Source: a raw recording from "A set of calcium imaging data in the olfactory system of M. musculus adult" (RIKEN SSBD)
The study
The authors use in vivo two-photon GCaMP imaging of sensory neuron cell bodies, their axon terminals in olfactory bulb glomeruli, and mitral/tufted (M/T) cells, to compare activity during nasal airflow (natural breathing, artificial sniffing or continuous flow) and during odors at several dilutions.

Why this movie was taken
It is one of a series of short scans of the dorsal bulb in an anesthetized mouse, recording ongoing activity with no odor listed. GCaMP3 (brighter when calcium rises) reports M/T cell dendrites in glomeruli. Both panels show the same 509 x 56 µm strip, 0.66 µm per pixel. Top, gray: fluorescence, fixed contrast, lightly smoothed. Bottom: dF/F against the mean of the whole movie, 5 µm blur; black no change, red +12%, yellow +32%, white +60% or more, blue -10%, cyan -20%. Blue means below the movie mean, not necessarily below rest. Detector offset was not subtracted, and motion and bleaching were not corrected. There are 120 frames, 0.061 s apart, 0.0 to 7.3 s. Sniff times and the airflow condition of this file are unknown; individual glomeruli are not labeled.

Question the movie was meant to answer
Without a listed odor, does calcium in M/T cell dendrites change over time, and if so where, with what timing, and is it alike across the strip?

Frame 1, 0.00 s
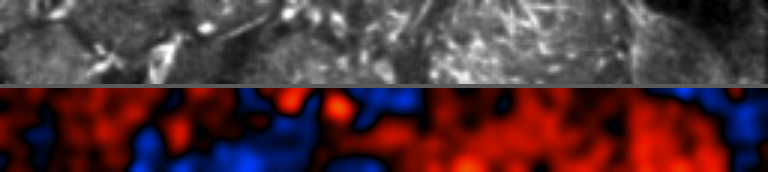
Mitral and tufted (M/T) cells are the output neurons of the olfactory bulb. Their apical dendrites branch into tufts inside glomeruli, where axons of sensory neurons sharing one odorant receptor release glutamate onto them. External tufted cells amplify this drive, while periglomerular and short-axon cells restrain it. Many sensory neurons also respond to airflow pressure, so in other work inhalation alone can pace M/T activity. Here GCaMP3 reports dendritic calcium, which enters with synaptic input and back-propagating spikes. With no odor listed, the movie asks whether breathing, airflow or intrinsic firing moves that calcium, and whether glomeruli move together.

The strip cuts through several rounded glomeruli filled with fine neuropil. One large glomerulus holds a dense mesh of bright dendrites and adjoins a smoother, dimmer one; the bright compact profiles between other glomeruli are probably tufted cell bodies or thick dendrites.

Calcium is already uneven. The meshed glomerulus and its smooth neighbour sit modestly above their movie mean, roughly 5–10%, whereas part of the tissue around the darker gap between other glomeruli sits below it. That fits glomeruli being at different levels of activity, but one frame cannot show whether calcium is rising or decaying, and uncorrected bleaching would also lift early values.

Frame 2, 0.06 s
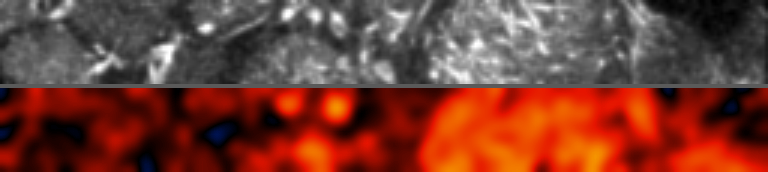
Calcium climbs in the dendritic tufts of the large meshed glomerulus, from about 6% to 16% above its mean within one 61 ms frame. The increase spans most of the glomerulus and largely stops at its near border. That fits M/T cells sharing one sensory input being excited together, probably by receptor-axon glutamate amplified through external tufted cells. Inhalation could supply this drive, but so could an intrinsic burst, and sniff times are unknown.

The glomerulus beyond the bright compact profiles makes a larger jump, from slightly below its mean to about 12% above, while those profiles go from about 6% to 13%. The far glomeruli change less and patchily, and the smooth neighbour, already about 9% high, stays level, so it is not rising with the meshed glomerulus. The response therefore looks shared but unequal. The tissue is displaced by no more than about 0.2 µm, and bright dendrites and dim neuropil of the meshed glomerulus brighten in proportion, so movement is a poor explanation. Later frames must show whether the rise continues.

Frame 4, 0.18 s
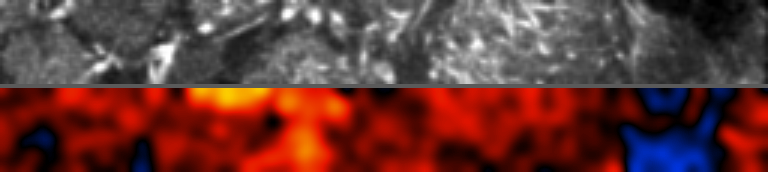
Calcium now diverges between glomeruli. A small group of dendrites at the edge of the strip, probably part of another glomerulus beside the compact profiles, jumps from about 7% to 26% above its mean at 0.12 s and holds there. The long bright process near it climbs too, from 5% to 15%. Meanwhile the meshed glomerulus falls in steps from 16% to about 6%, and its smooth neighbour falls faster, from 10% through 3% to about 5% below its mean. The compact profiles and the glomerulus beyond them hold near 15%.

Separate receptor inputs, each amplified by its own external tufted cells, could produce this staggering, with M/T cells of one glomerulus firing as another's drive ends. Inhibition between glomeruli could also contribute, but nothing here shows it.

The fall takes two frames and is fast, yet GCaMP3 signals decay in about 0.2 s in beating heart cells (PMC4630588), so calcium can plausibly drop this quickly once excitation stops. Tissue displacement stays under 0.2 µm, and bright and dim parts of the meshed glomerulus fade together, which argues against movement.

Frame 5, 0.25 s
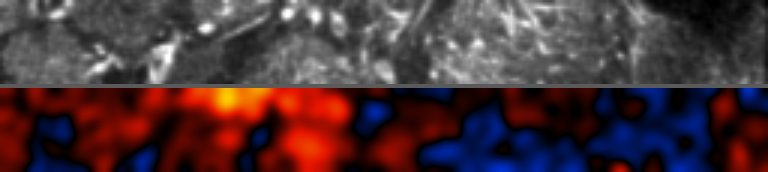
Calcium keeps falling in the dendrites of the large meshed glomerulus, from about 6% above its mean to its mean. Its M/T cells have probably lost most of the shared excitation while calcium is pumped out and unbinds from GCaMP3. Loss of receptor-axon drive or local inhibition could both end the activity, and these frames cannot separate them.

The decline is selective. The small dendrite group beside the compact profiles keeps a core near 28%, though its flanks fade, the long bright process stays near 15%, and the glomerulus beyond the profiles slips from about 15% to 10%. The far glomeruli dip only slightly and patchily. Glomeruli therefore differ in how long calcium stays raised, which uniform bleaching would not produce.

The smooth neighbour stops falling and sits about 3–5% below its mean. It reached this low before the meshed glomerulus did, so its M/T cells probably lost their drive earlier. Bright and dim parts of the meshed glomerulus fade in proportion, so the fall is better read as calcium than as movement.

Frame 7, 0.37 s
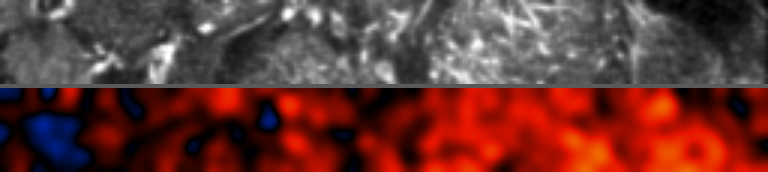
Calcium rises again in the dendrites of the meshed glomerulus and, ahead of it, its smooth neighbour. The neighbour goes from about 3% below its mean to 7% above in one frame, then to 13%. The meshed glomerulus first passes its mean, at about 3%, then reaches about 10% throughout. A rise over two frames suits GCaMP3 responding to fresh M/T excitation, with the two glomeruli probably receiving separate inputs at slightly different times.

Elsewhere the order differs. The small dendrite group decays from 22% through 14% to about 9%, and the compact profiles drift down to 8%. The glomerulus beyond them drops to its mean at 0.31 s, then starts up again to about 7%, level with its neighbours' new rise. Different input timing could explain these opposite changes; lateral inhibition is possible but untested.

The meshed glomerulus's second rise comes about 0.3 s after its first, compatible with breathing. The change in brightness stops at glomerular borders and the tissue stays in place to within about 0.2 µm, so repeated tissue movement is the less likely source.

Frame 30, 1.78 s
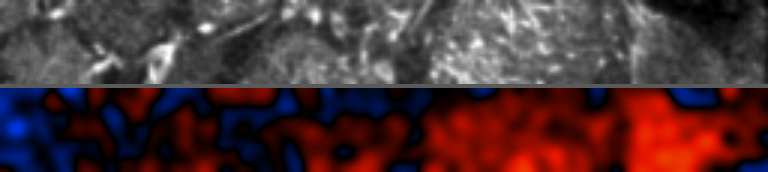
M/T dendrites in the meshed glomerulus and its smooth neighbour now rise and fall repeatedly and out of step. The neighbour peaks at 0.67, 1.04, 1.41 and 1.78 s, and the meshed glomerulus one frame later at 0.74, 1.10 and 1.47 s. At 1.53 s the neighbour is already about 4% below its mean; it recovers by 1.66 s and is now 12% above, while the meshed glomerulus stays about 5% low until 1.72 s, then returns to 5% above. The cycle of about 0.36 s, near 2.8 Hz, fits the 2–4 Hz breathing of anesthetized rodents (PMC7378796), so airflow-driven input at different phases is the likely cause.

The long bright process has its own later turn, peaking around 10% at 0.86, 1.23 and 1.59 s, as the meshed glomerulus falls; the small dendrite group often joins it. One far glomerulus adds a single slower event, about 8% at 1.29 s and gone by 1.53 s, so not all activity follows the cycle.

Meshed peaks shrink from 10% to about 6%, but the neighbour's latest is as large as at 0.37 s, so bleaching alone cannot explain the loss.

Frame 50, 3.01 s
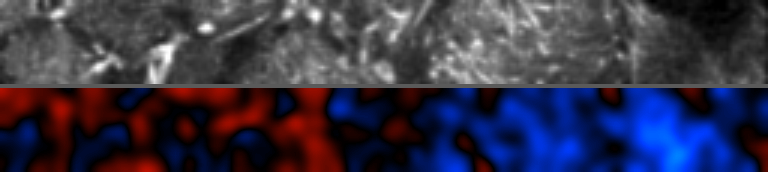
Dendrites in a third glomerulus, the small rounded one beyond the compact profiles beside the meshed glomerulus, now take a turn. Near their mean at 2.45 s, they reach about 16% by 2.57 s and 19% at 2.70 s, with a core near 29%, fill the glomerulus up to its curved border, then fall to about 6% by 2.82 s and 3% by 3.01 s. The confinement suggests M/T cells sharing one receptor input were probably excited together. They stay high for about 0.2 s while the meshed glomerulus passes from peak to trough, so this is more than one brief airflow response.

A far glomerulus fires in the same moment, jumping from its mean to about 12% at 2.57 s and fading over the next 0.2–0.3 s, while the glomerulus between them barely changes. A shared input or chance coincidence could both explain this.

At the third glomerulus's peak the meshed glomerulus sits about 7% low; it then climbs to about 6% before dropping again. Its smooth neighbour again falls first, and only regains its mean this cycle. Because the meshed peak is preserved, uniform bleaching alone cannot explain that loss; weaker drive could.

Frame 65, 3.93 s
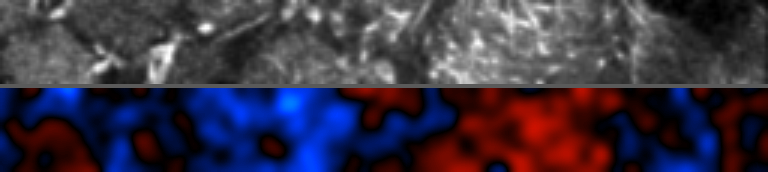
M/T dendrites in the third glomerulus, which peaked at 2.70 s, have gone quiet: their calcium drops below the movie mean by 3.13 s, reaches about 12% below at 3.62 s and stays low through two cycles. This is probably near rest rather than suppression, since its own large transient raises the mean. A peak that fails to return looks like an occasional burst or a stronger drive on some breaths.

The meshed glomerulus keeps its rhythm, peaking at about 8% at 3.25 s, 3% at 3.56 s and 4% now, from a trough of about 9% below its mean at 3.80 s. Its smooth neighbour again falls and recovers first, but weakens from 7% at 3.19 s to just its mean at 3.86 s. The lead is therefore stable while response size varies.

As the meshed glomerulus falls, the small dendrite group rises to about 10% at 3.37 s and again at 3.62 s, and the long bright process beside it to 6–8%, while the third glomerulus between them and the meshed one stays low. These dendrites therefore probably receive a later input of their own in each cycle.

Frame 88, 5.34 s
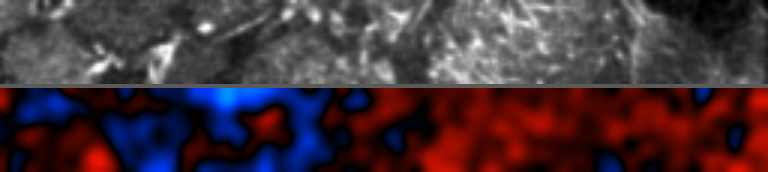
M/T dendrites in the meshed glomerulus and its smooth neighbour keep cycling, about every 0.35 s. The neighbour first weakens further, to peaks near its mean and a low of about 12% below at 4.41 s, then regains about 4–5% above from 4.54 s on. Its earlier weakening was therefore not simply bleaching; variable airflow drive fits better. It again falls and recovers about one frame ahead.

At 4.66–4.84 s a second cluster fires. The small dendrite group jumps from 10% below its mean to 15% above, the third glomerulus reaches about 9% at 4.78 s, and the compact profiles rise to about 6%, while the meshed glomerulus is already falling. The third glomerulus thus responds again, more weakly than at 2.70 s, then sinks to about 8% below. The small group falls to 15% below by 5.27 s, probably back to rest.

At the 5.15 s trough both cycling glomeruli sit about 8% low and much of the remaining strip also dips weakly, as a shared breathing input could produce. The recovery seems to start along one edge of both glomeruli, but that edge is scanned about 40 ms later in every frame, so it shows timing of the scan, not a tilt.

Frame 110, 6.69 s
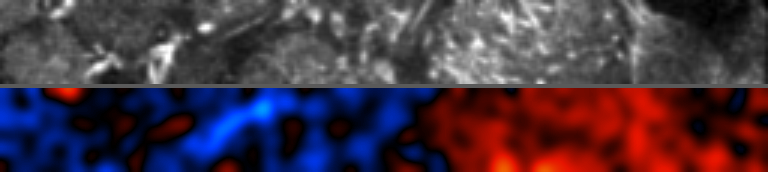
M/T dendrites in the smooth neighbour and the meshed glomerulus still take turns, now with cleaner separation. The neighbour reaches about 10% above its mean at 5.95 and 6.32 s and 7% at 6.63 s, when its rise stops at the shared border and the meshed glomerulus is still about 6% low. One frame later, the meshed glomerulus climbs to about 6%. This sharp boundary supports separately timed receptor inputs. The meshed glomerulus responds unevenly: at 5.70 s it only regains its mean, then recovers to about 5% by 6.01 s while the neighbour stays strong, so the two vary in strength independently.

The third glomerulus sits about 13% low at 5.58–5.95 s, then jumps to 9–10% at 6.13–6.19 s and again to 8% at 6.44 s, before returning to about its mean by 6.63 s. Both responses come as the meshed glomerulus falls, so it probably receives a later and intermittent drive. A far glomerulus also rises, about 7% at 5.52 s and 8% at 6.13 s.

The long bright process now shows a thin drop of about 10% along its length. It dims in one phase across its width, without a paired bright edge, so its calcium is probably low there between later turns, with some bleaching.

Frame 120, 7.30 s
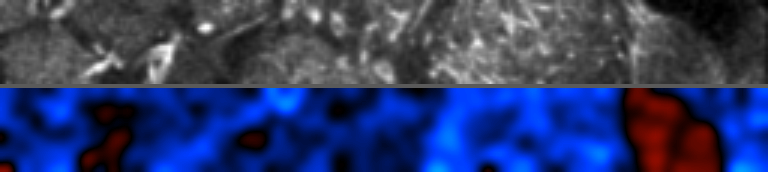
M/T dendrites in the three active glomeruli take turns within one cycle of about 0.35 s. The smooth neighbour starts first, reaching about 6% above its mean at 6.99 s while the meshed glomerulus is still about 6% low. The meshed glomerulus joins at 7.05 s, and the third glomerulus, only starting then, peaks near 9% at 7.11 s and stays raised as the others fall. By 7.30 s the neighbour is rising again, confined within its curved outline, while the meshed glomerulus is about 9% low.

This order fits separate receptor inputs driven at different phases of a breath, with a late phase for the third glomerulus; only its strength varies. The meshed glomerulus's fall of about 12 points over two frames is fast but no faster than the third glomerulus's fall after 2.70 s. Its bright dendrites and dim neuropil fade together and the timing changes in a step at the shared border, so a travelling tissue movement is unlikely. One far glomerulus stays about 6–8% low and the other near its mean, without a clear rhythm, probably from weak drive plus some bleaching.

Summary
M/T dendrites in each glomerulus share input from sensory neurons expressing one odorant receptor, amplified by external tufted cells and shaped by local inhibition. With no odor listed, their calcium still fluctuated. The meshed glomerulus was high at 0.06 s and at its mean by 0.25 s, while a small dendrite group beside the compact profiles stayed high until about 0.3 s. The meshed glomerulus and its smooth neighbour then cycled every 0.35 s (2.85 Hz, about 20 cycles), swinging roughly 8–10% either way before scaling for detector offset. The neighbour led on every cycle, by about 60 ms. The long bright process followed the meshed glomerulus by about 80 ms, most clearly in the first half.

The third glomerulus behaved differently. It had strong episodes at about 0.1–0.25, 2.5–2.8 and 6.1–6.2 s, a weaker one at 4.7–4.8 s, and low spells at 3.1–4.3 and 5.2–6.0 s; its small rhythmic part came about 0.1 s after the meshed glomerulus. A far glomerulus fired briefly at 1.3, 2.6, 5.5 and 6.1 s. By 7.30 s most of the strip was below its mean, while the neighbour was rising alone. Airflow-driven input probably sets the fast rhythm.

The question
Mostly answered. Calcium changes without a listed odor, and not alike across the strip. Two glomeruli cycle rapidly with a small, constant offset (1.78, 6.63–6.69 and 7.30 s), while the third and one far glomerulus add irregular episodes, sometimes together (2.57 s). Several checks favour calcium over tissue movement: displacement stays within about 0.2 µm, sharpness does not follow the rhythm, bright and dim dendrites change by the same fraction, and the timing jumps at the glomerular border. Two other fields of this series also pulse near 2.9 Hz, glomerulus by glomerulus. What remains open is the driver. The rate matches breathing in anesthetized rodents (2–4 Hz; PMC7378796), but sniff times and airflow condition are unknown. No calcium-insensitive marker was recorded, and 61 ms frames blur the size of each response.

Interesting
1. The smooth neighbour leads the meshed glomerulus on every cycle, although response sizes vary independently. Their receptor inputs may differ in airflow sensitivity or arrival time, so that phase is more stable than strength. High confidence in the order, moderate in a neural cause. Record respiration with a calcium-insensitive red reference, scan faster, and block the nostril.

2. The third glomerulus strengthens and weakens over roughly 1.5–2.5 s, across several fast cycles. External tufted bursting or slow inhibitory modulation could gate its response. High confidence in the pattern, low in mechanism. Make longer recordings, image receptor axons simultaneously, and block glutamate or GABA receptors locally.

3. The small dendrite group held about 22% at 0.25 s while the meshed glomerulus faded, rose again to about 10% at 3.4–3.6 s and 15% at 4.72 s, and fell to about 13–15% below its mean from 5.3 to 5.6 s. It pulses weakly and late in the cycle, so it may belong to a glomerulus outside the strip, or to a few tufted cells bursting on top of the rhythm. Moderate confidence in the events, low in identity. Image a wider field in several planes, with sparse labelling to trace the dendrites.

